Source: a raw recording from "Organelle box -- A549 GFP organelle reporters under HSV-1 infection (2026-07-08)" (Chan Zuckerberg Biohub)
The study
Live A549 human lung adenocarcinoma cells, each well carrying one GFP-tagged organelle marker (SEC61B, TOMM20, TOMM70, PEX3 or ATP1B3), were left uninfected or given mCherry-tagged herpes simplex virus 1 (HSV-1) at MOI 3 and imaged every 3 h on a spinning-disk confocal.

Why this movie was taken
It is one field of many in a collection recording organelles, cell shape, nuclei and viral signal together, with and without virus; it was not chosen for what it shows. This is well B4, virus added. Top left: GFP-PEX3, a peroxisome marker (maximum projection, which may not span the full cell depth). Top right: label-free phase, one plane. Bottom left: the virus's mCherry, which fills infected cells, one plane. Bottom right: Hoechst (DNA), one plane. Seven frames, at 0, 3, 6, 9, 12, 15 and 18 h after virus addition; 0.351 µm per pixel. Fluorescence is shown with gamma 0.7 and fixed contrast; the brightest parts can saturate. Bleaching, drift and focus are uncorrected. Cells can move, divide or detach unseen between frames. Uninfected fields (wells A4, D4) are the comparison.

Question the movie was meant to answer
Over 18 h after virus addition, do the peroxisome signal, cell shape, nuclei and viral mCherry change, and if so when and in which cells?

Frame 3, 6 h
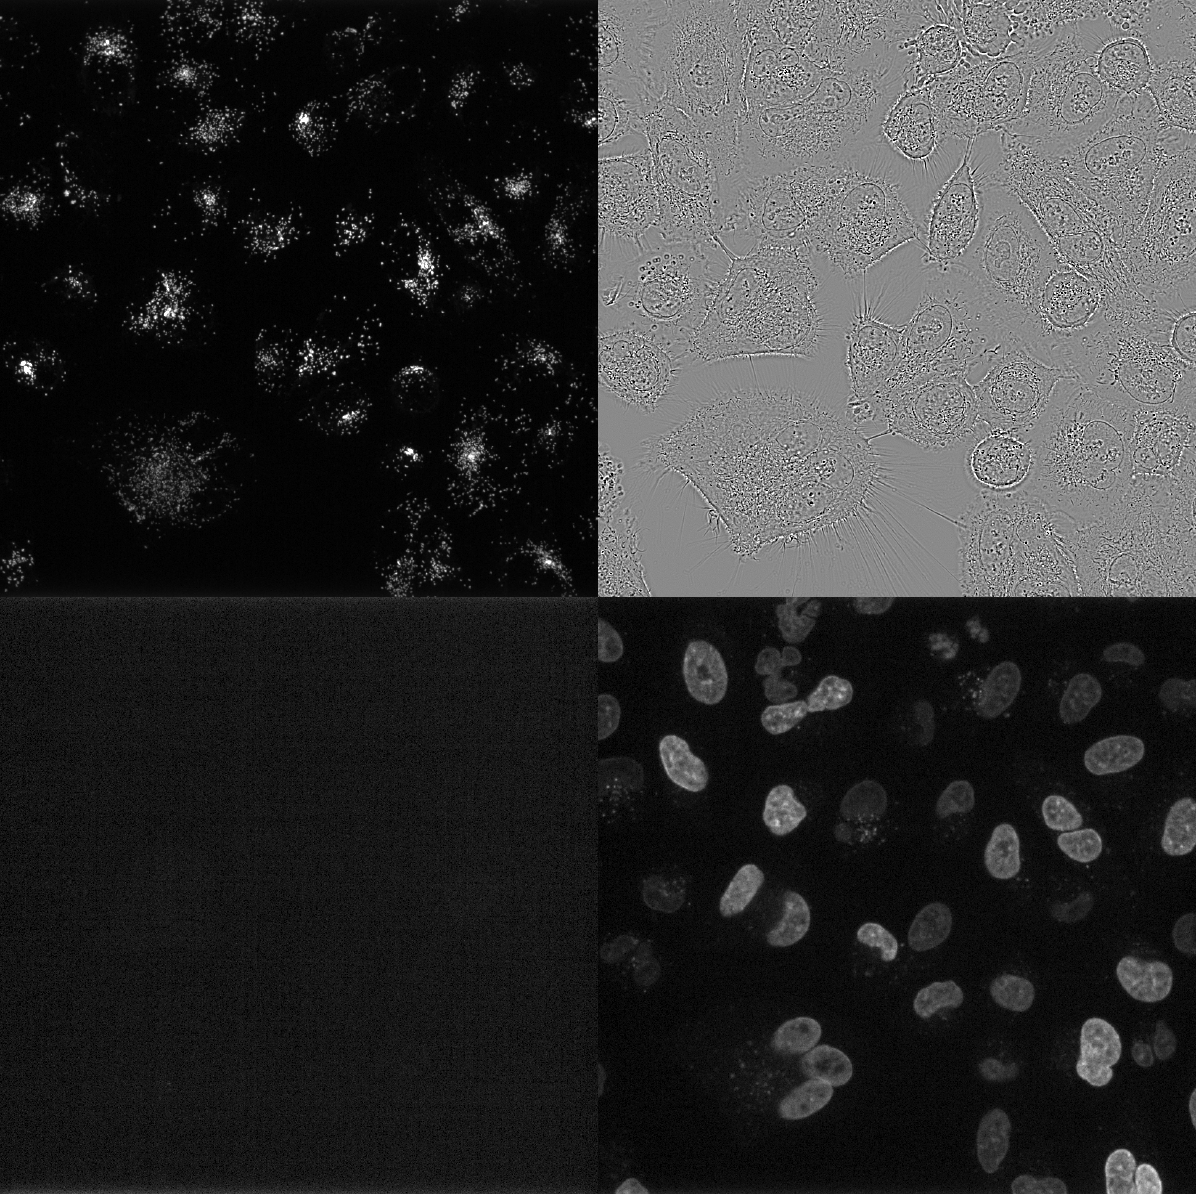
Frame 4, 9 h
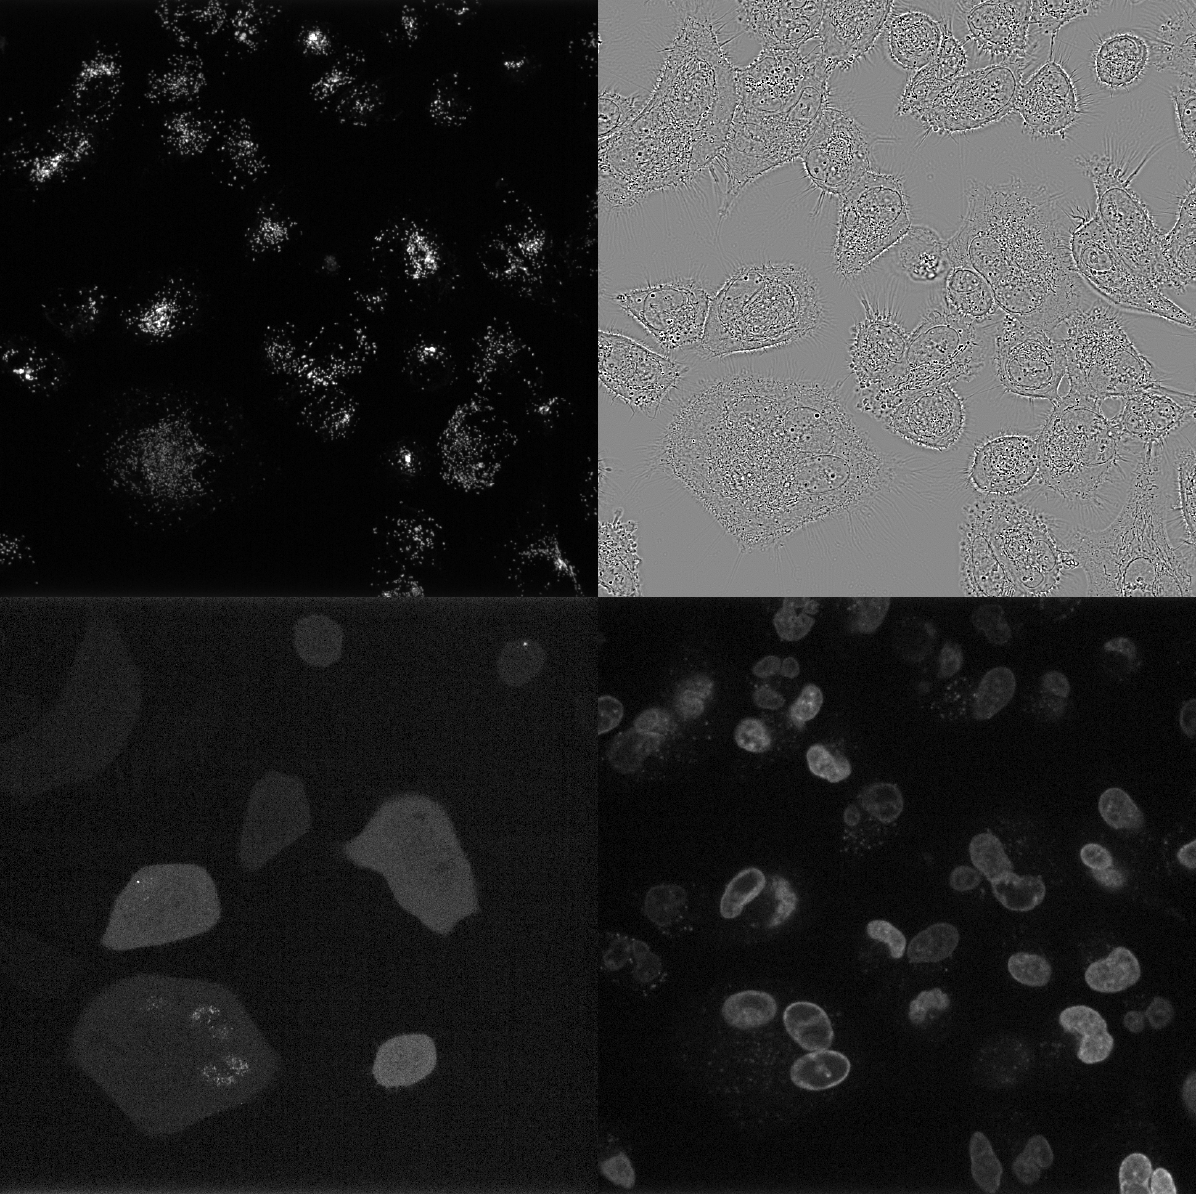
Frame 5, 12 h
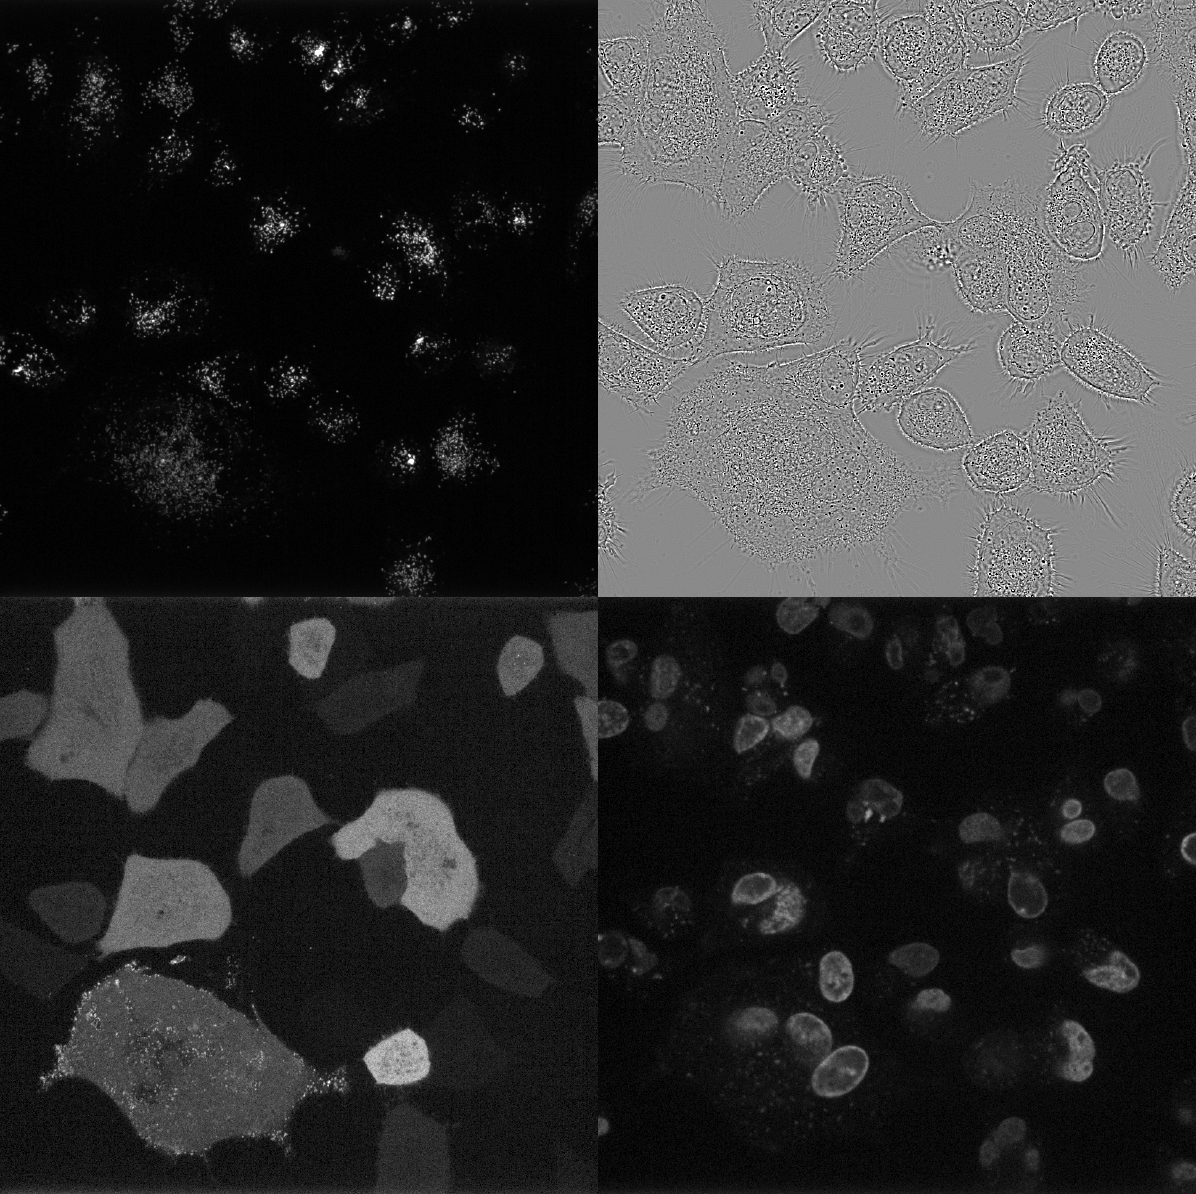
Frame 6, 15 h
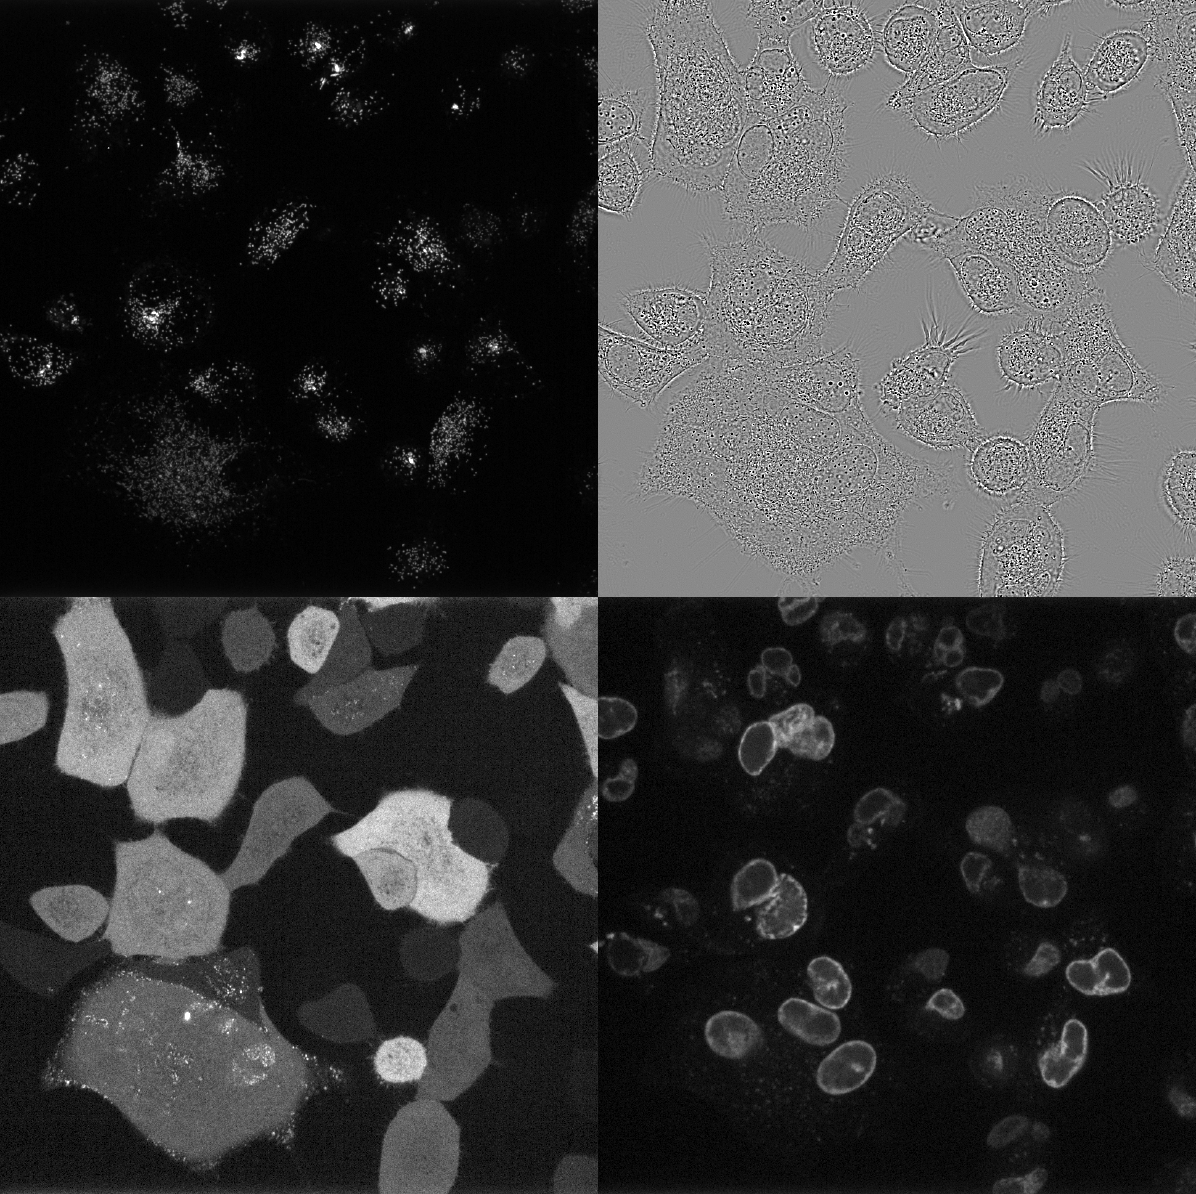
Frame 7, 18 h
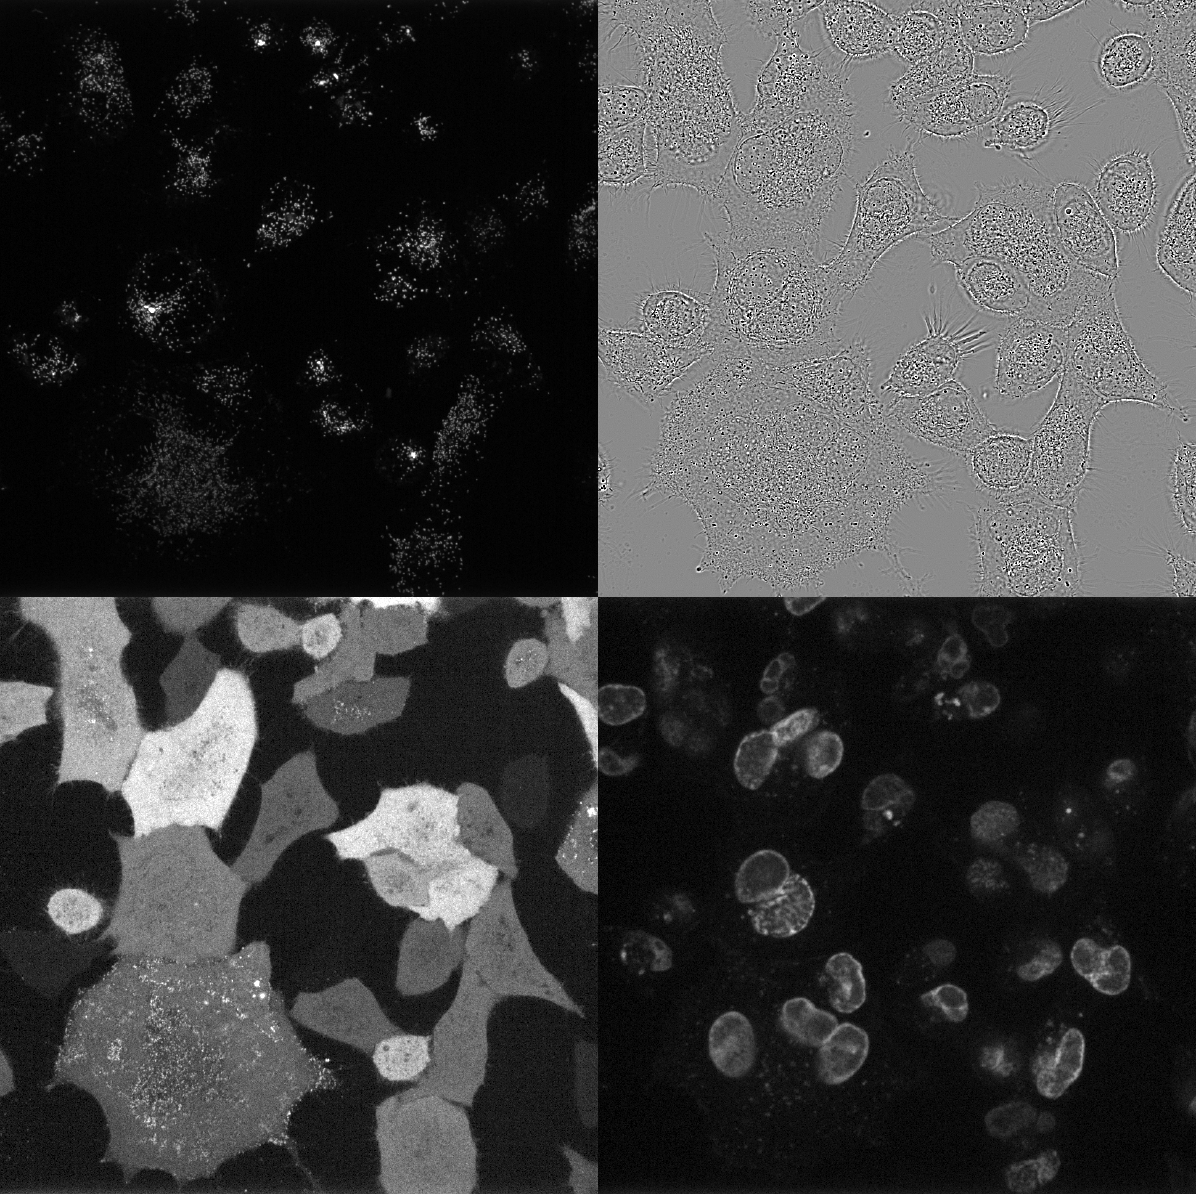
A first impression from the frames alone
Particle-like mCherry and diffuse mCherry are uncoupled between infected cells. Frames: the giant cell carries abundant mCherry puncta with only moderate diffuse signal from 12 h. A weakly positive cell in the upper field also shows a central cluster of puncta at 15-18 h. The brightest flat cells are mostly smooth. Established: HSV-1 gene expression does not guarantee productive assembly, and tagged capsid protein can aggregate. Inference: cells may differ in late-gene or assembly success independently of reporter level. Alternatively, a high diffuse background hides puncta in the brightest cells. If the puncta are capsids or virions, reporter brightness would be a poor proxy for virus yield.

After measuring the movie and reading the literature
Red virus specks mark mainly large infected cells
In herpes-infected lung cells a few cells, mostly unusually large ones, show bright red specks while most others with the same overall red glow do not; the very brightest cells glow too strongly for such specks to be seen, and nothing here shows that the specks are virus particles.

The tests that would decide the reader's inference - naming the mCherry-tagged protein, staining capsid, electron microscopy, full mCherry stacks - cannot be run here. The record says only that mCherry fills infected cells. Whether the puncta are virus particles is therefore unknown.

The puncta exist. The giant multinucleate cell has them from 9 h, with 27 of 27 in its nuclei, which occupy a quarter of its area, in Hoechst-poor zones. Later they lie mostly in the cytoplasm and at the edge. That sequence suits capsid assembly and exit, but does not generalise: spots favour nuclei at the earliest punctate frame in 3 of 6 cells tested and not in the other 3. The weak upper cell named by the reader has puncta mainly beside its nucleus, over cytoplasmic Hoechst granules already present hours before, so lysosomal or similar material is a serious rival. Faint spots near the giant cell's nuclei at 0-3 h add a small caveat.

The comparison with the brightest cells mostly fails. Pasting the giant cell's strong spots into other cells recovers about 50 of 54 at 350-520 units, but about 4 of 29 above 600, where clipping also occurs. At 350-521 units, 12 of 14 segments have no strong spots, one has 3, and one large C_4_4 cell has 67. The relation is loose, not inverse.

At matched moderate brightness, 6 of 31 cells at 18 h and 3 of 20 at 15 h carry strong spots, with counts far more uneven than chance. But the excess is concentrated in large cells. Among ordinary-sized segments it is absent at 15 h (p=0.45) and borderline at 18 h (p=0.05). So the claim that survives is narrow: a few, mostly large, cells are punctate at a brightness at which most cells are not. Puncta in a minority of cells repeat in 3 of 3 other infected movies, from two wells in all, and not in 2 uninfected ones.

Imaging could produce part of this. mCherry is a single slice, not a projection, so a flat giant cell shows more of its contents in focus; a crude nuclear-sharpness proxy found no such link but cannot exclude it. Fixed contrast clips bright cells, image reduction blurs small spots, and automatic segmentation splits or merges some cells.

Nearest work: late-protein reporter level predicts HSV-1 yield above a threshold, against the reader's wider claim; tagged VP26 can aggregate in nuclei without capsids; output varies a thousandfold between cells. What is left as new is a small descriptive count.

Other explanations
1) Capsids or other viral structures, differing between cells in assembly (about 25% that this is the cause of the cell differences). For: giant cell 27/27 nuclear at 9 h, Hoechst-poor, later at the edge. Against: nuclear start in only 3 of 6 cells; even filling of most cells, nucleus included, suits a soluble reporter; 3 h gaps prevent tracking. 
2) High diffuse background hides puncta: sufficient above 600, not at 150-300; alone about 10%. 
3) Aggregated tagged protein: fits large clumps in the C_4_2 right cell (13/13 and 14/16 in the nuclear mask at 15 and 18 h), though only 8/15 at 12 h. A contributor in some cells, about 30%. 
4) Lysosomal/endosomal mCherry or shed material: fits the upper cell over Hoechst granules and puncta outside cell borders, and non-nuclear starts in 3 of 6 cells; cannot explain the giant cell's 9 h pattern. About 50% for the upper cell. 
5) Mixed virus stock (fusion plus soluble mCherry): untested, about 10%. 
6) GFP or Hoechst bleed-through: disfavoured in the giant cell, undecided in the small cells. 
Contributors overlap, so figures need not sum to 100.

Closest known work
Nearest: PMC12153267 (opened, passages): Venus-Us11 HSV-1, cells sorted by late-protein level; nucleocapsid maturation and yield start above a threshold, and above it brightness tracks titre (r=0.87; 0.46 below). Same question, and it argues against brightness being a poor proxy for a late reporter. Differs: sorted pools, titre and EM, no puncta per live cell. 
PMC3432071 (opened, passages): tagged VP26 forms nuclear aggregates, often without capsids, depending on tag, cell type and stage. Known tag, fixed cells. 
PMC12716837 (opened, passages): eYFP-VP26 puncta identified as nuclear, cytoplasmic and extracellular capsids by correlative imaging; different virus and cells. 
PMC12455958 (opened, passages): progeny per cell spans three orders of magnitude with YFP-ICP4/RFP-VP26 HSV-1; no puncta-versus-diffuse comparison in passages read. 
PMC7948757 (opened, passages): eYFP-ICP0/gC-mCherry, infection stages vary between cells at each time. 
PMC10374626 (opened, passages): single-cell HSV-1 states, includes A549. 
PMC6570482 (opened, keyword search no match; abstract): most infected cells give few or no progeny. 
PMC3116869 (abstract only): pseudorabies VP26-mRFP accumulates in nuclei while a dTomato reporter fills the cell. 
Left as new: only the matched-brightness puncta count in live A549 cells and its dependence on large cells.

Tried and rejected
'Puncta begin in nuclei' as a general rule: rejected, 3 of 6 cells. 'Independent of reporter level in ordinary cells': not supported, p=0.45 at 15 h and 0.05 at 18 h in segments <8000 px. 'Brightest cells are smooth': not testable above 600 units. Correlation of density with diffuse level: none, and confounded by detection. Nuclear puncta preceding diffuse signal in the giant cell's dim neighbour: dropped, nucleus already 36 vs 30 background and 5 spots in the ring against 7 in the nucleus. Hoechst and PEX3 colocalisation in small cells: too few spots. First segmentation split the giant cell and was replaced by merging. A check failed on syntax; corrected as a check.

